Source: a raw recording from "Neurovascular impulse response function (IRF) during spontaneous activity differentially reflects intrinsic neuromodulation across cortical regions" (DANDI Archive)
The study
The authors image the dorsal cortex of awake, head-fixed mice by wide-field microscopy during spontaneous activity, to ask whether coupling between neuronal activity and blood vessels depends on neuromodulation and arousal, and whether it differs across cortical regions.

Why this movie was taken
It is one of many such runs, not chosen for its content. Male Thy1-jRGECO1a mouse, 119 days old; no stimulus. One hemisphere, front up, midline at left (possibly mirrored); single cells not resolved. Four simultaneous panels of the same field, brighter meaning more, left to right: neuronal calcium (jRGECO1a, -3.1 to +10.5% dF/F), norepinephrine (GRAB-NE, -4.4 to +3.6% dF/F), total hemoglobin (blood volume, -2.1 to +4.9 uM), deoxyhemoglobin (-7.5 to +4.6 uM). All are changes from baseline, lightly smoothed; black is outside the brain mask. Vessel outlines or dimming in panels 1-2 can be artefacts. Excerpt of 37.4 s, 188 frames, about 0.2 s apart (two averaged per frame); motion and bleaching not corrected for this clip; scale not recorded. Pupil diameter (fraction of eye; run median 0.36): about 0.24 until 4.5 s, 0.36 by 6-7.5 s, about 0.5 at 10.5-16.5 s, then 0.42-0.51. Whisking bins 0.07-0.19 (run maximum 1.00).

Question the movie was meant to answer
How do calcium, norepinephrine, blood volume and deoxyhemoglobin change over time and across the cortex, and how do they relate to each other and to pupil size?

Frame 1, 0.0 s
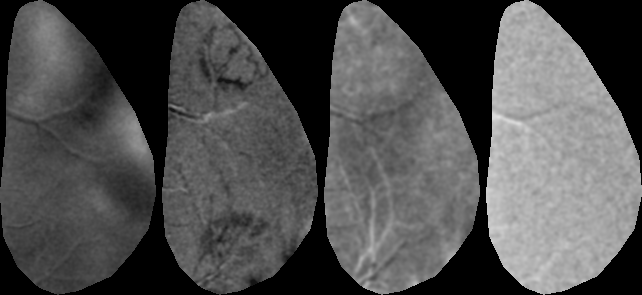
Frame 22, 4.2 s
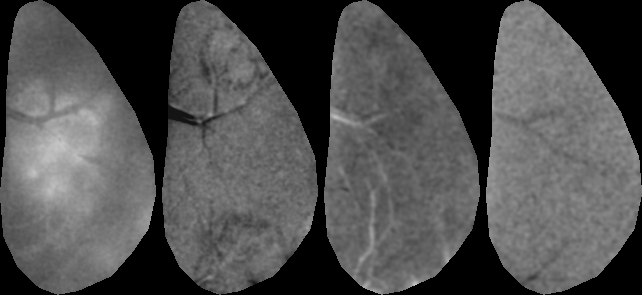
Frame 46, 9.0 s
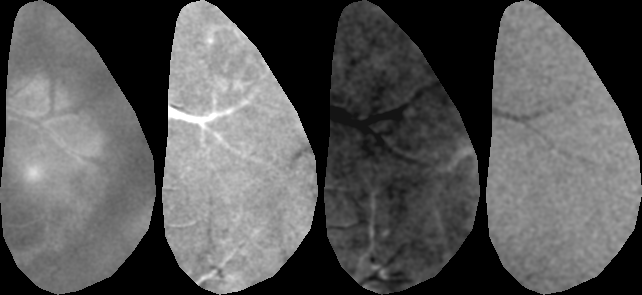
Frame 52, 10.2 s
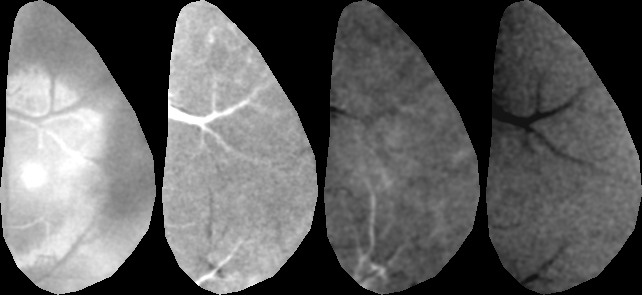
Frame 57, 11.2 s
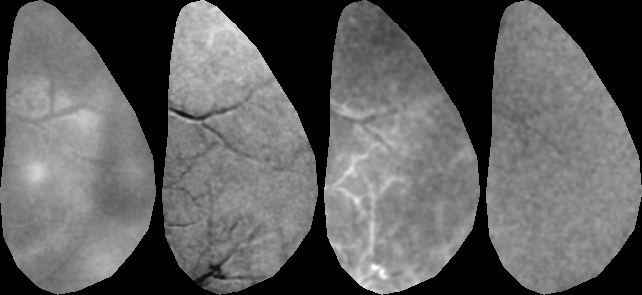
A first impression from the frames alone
Ring-minus-surround GRAB-NE contrast may give a readout of norepinephrine that resists absorption. Seen: the fixed patches are darker than their surround near 0-5, 17.4-20.2, 23.4 and 26.6 s and brighter near 10.6, 13.8-14.8, 24.8-25.6 and 33.6-37.4 s, while blood volume inside them differs little from their surround. Established: absorption scales fluorescence multiplicatively, so with equal blood change it should give equal dF/F in strongly and weakly expressing tissue. Inference: contrast between patch and surround should then come mainly from sensor response, making it an internal hemodynamic control. Read this way, norepinephrine itself would be low during burst trains with filling and high during emptying, which partly rescues constriction by norepinephrine. An unsubtracted camera or light offset would break the argument, because it makes dF/F larger wherever baseline fluorescence is high.

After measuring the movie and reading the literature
Sensor patch contrast still follows blood volume
Fixed patches in the norepinephrine channel swing about 1.5 times as far as nearby cortex, but in all 8 patches measured, from two mice, the patch-minus-surround difference still falls as blood volume rises, so it has not been shown to be a norepinephrine signal free of blood absorption.

What would settle this could not be run: no raw baseline frames, dark level or inert-sensor movie is available.

In a GRAB-NE mouse, a frontolateral ring and a posterior patch change more than the cortex around them. This is real. Both are darker or brighter than surround as the first reader said in all 8 windows. Their slow swings are about 1.5 times those of the surround, beyond anything the ring mask gives at 464 other places. Blood volume inside and outside is nearly equal. Similar zones appear in three of five other movies, from two mice in all, and are absent from two further mice. Patchy expression is the natural reading, but it is inferred.

The proposal was that subtracting surround from patch cancels absorption and leaves norepinephrine. In 8 of 8 zones the zone still falls more steeply with blood volume than its surround, by 0.28-0.77% per uM, even with masks chosen on the other half of the clip. In the main movie the blood-locked part is enlarged about as much as the pupil-locked part, surround predicts 75% and 86% of the contrast, and the remainder has no relation to the pupil. There the contrast is slightly more tied to blood volume than the plain surround, and no better tied to the pupil.

Real norepinephrine that constricts vessels, as the dataset's abstract argues, would also oppose blood volume, but should lead it. In 7 of 8 zones the opposition peaks at zero lag or with blood volume 0.2 s ahead. Extra darkening at arterioles is steeper in 5 of 7 testable zones, 4 of them clearly. Slow oscillations and 0.2 s frames make lags imprecise.

Several results go the other way. In the second mouse (rec_16124024) both contrasts follow the pupil better, and blood volume less, than the surround does, though the size of the pupil effect depends on the model. Its front zone leads blood volume by 0.2 s. Neither testable ring shows steeper arteriole darkening, and the main ring had too few pixels. Fast blood-locked fluctuations largely cancel in the first mouse, not in the second. At 0-4 s the contrast is low with a small pupil and little filling. So the contrast is a mixture with some arousal-linked signal, and its share may differ between mice.

Why the blood-locked part is larger in zones is untested: light offset, background dilution, sensor depth or true norepinephrine. The authors' baseline division and correction could shape it. Published widefield GRAB-NE responses can resemble those of inert GFP (PMC12119086). This contrast should not be used to claim that norepinephrine is low during filling. The study's paper was not found in the open archive.

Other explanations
1. Contrast is mostly real norepinephrine opposing HbT (about 25%). For: pupil-linked part after removing HbT (main 0.72, 0.78), rec_16124024, fast cancellation, and the dataset abstract's NE-linked vasoconstriction. Against: no lead over HbT in 7 of 8 zones, nothing pupil-linked beyond a scaled surround in the main movie, steeper arteriole slope in 5 of 7.
2. Unsubtracted camera or stray-light offset (a mechanism within the best explanation; about 35% as a contributor). For: enlarges slow signals together. The 2024 instrument paper divides each image by its baseline and the passages read mention no dark subtraction. Against: fast gain is only 1.13-1.29, so one gain does not fit; with correction applied, offset alone predicts positive HbT slopes in weak tissue, but surround slopes are negative in 7 of 7 (inference). Needs raw frames.
3. Different fluorophore depth, hence path length (about 30% as a contributor). For: published absorption effects vary with depth and area. Not testable here.
4. Motion or clipping (under 5%): low clipping, motion r about 0.3.
5. Larger blood change inside the zones (under 5%): HbT difference too small.

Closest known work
Nearest: PMC12119086 (opened in passages), GFP and GRAB signals in mouse cortex. Widefield GRAB-NE1m responses resembled GFP responses, and absorption effects varied with depth and area. In its two-photon data peak GFP dF/F did not depend on expression level, 'assuming the baseline fluorescence F0 is above the noise floor', which states both the first reader's premise and its caveat. Differs: no patch-minus-surround contrast. Left as new: only the measurement that in these 8 zones such a contrast still carries an HbT-locked part.
PMC11177117 (opened in passages): GRAB-ACh with jRGECO1a and hemoglobin; correction by absorption coefficients and assumed path lengths; 3-9% jRGECO1a crosstalk at 470 nm. Differs: acetylcholine, no zones analysed.
PMC11957252 (title and abstract only): isosbestic and regression correction for photometry; same aim, different method.

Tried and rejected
Saturated baseline as cause of the quiet ring centre: not supported; core follows surround with gain 0.87, r 0.95, and keeps similar fast noise, 0.86.
Lag of contrast against calcium: weak and inconsistent between movies.
Pupil gain in rec_16124024: depends on the model (front zone 2.31 with shared HbT; 0.84 with separate HbT traces), so it cannot decide either way.
Movies without zones as a null: broad regional gains 0.70-1.19, below the zones' 1.35-1.5.
Sign of fast HbT coupling as a test of whether blood correction was applied: positive in the three runs of this mouse and in rec_16123998, absent in rec_16124024 and rec_16123995, so suggestive only. Fast cancellation fails in rec_16124024, where contrast keeps -0.41 and -0.20.
Arteriole slopes in a check had no intervals; a check added them on up to 150 pixels per group.

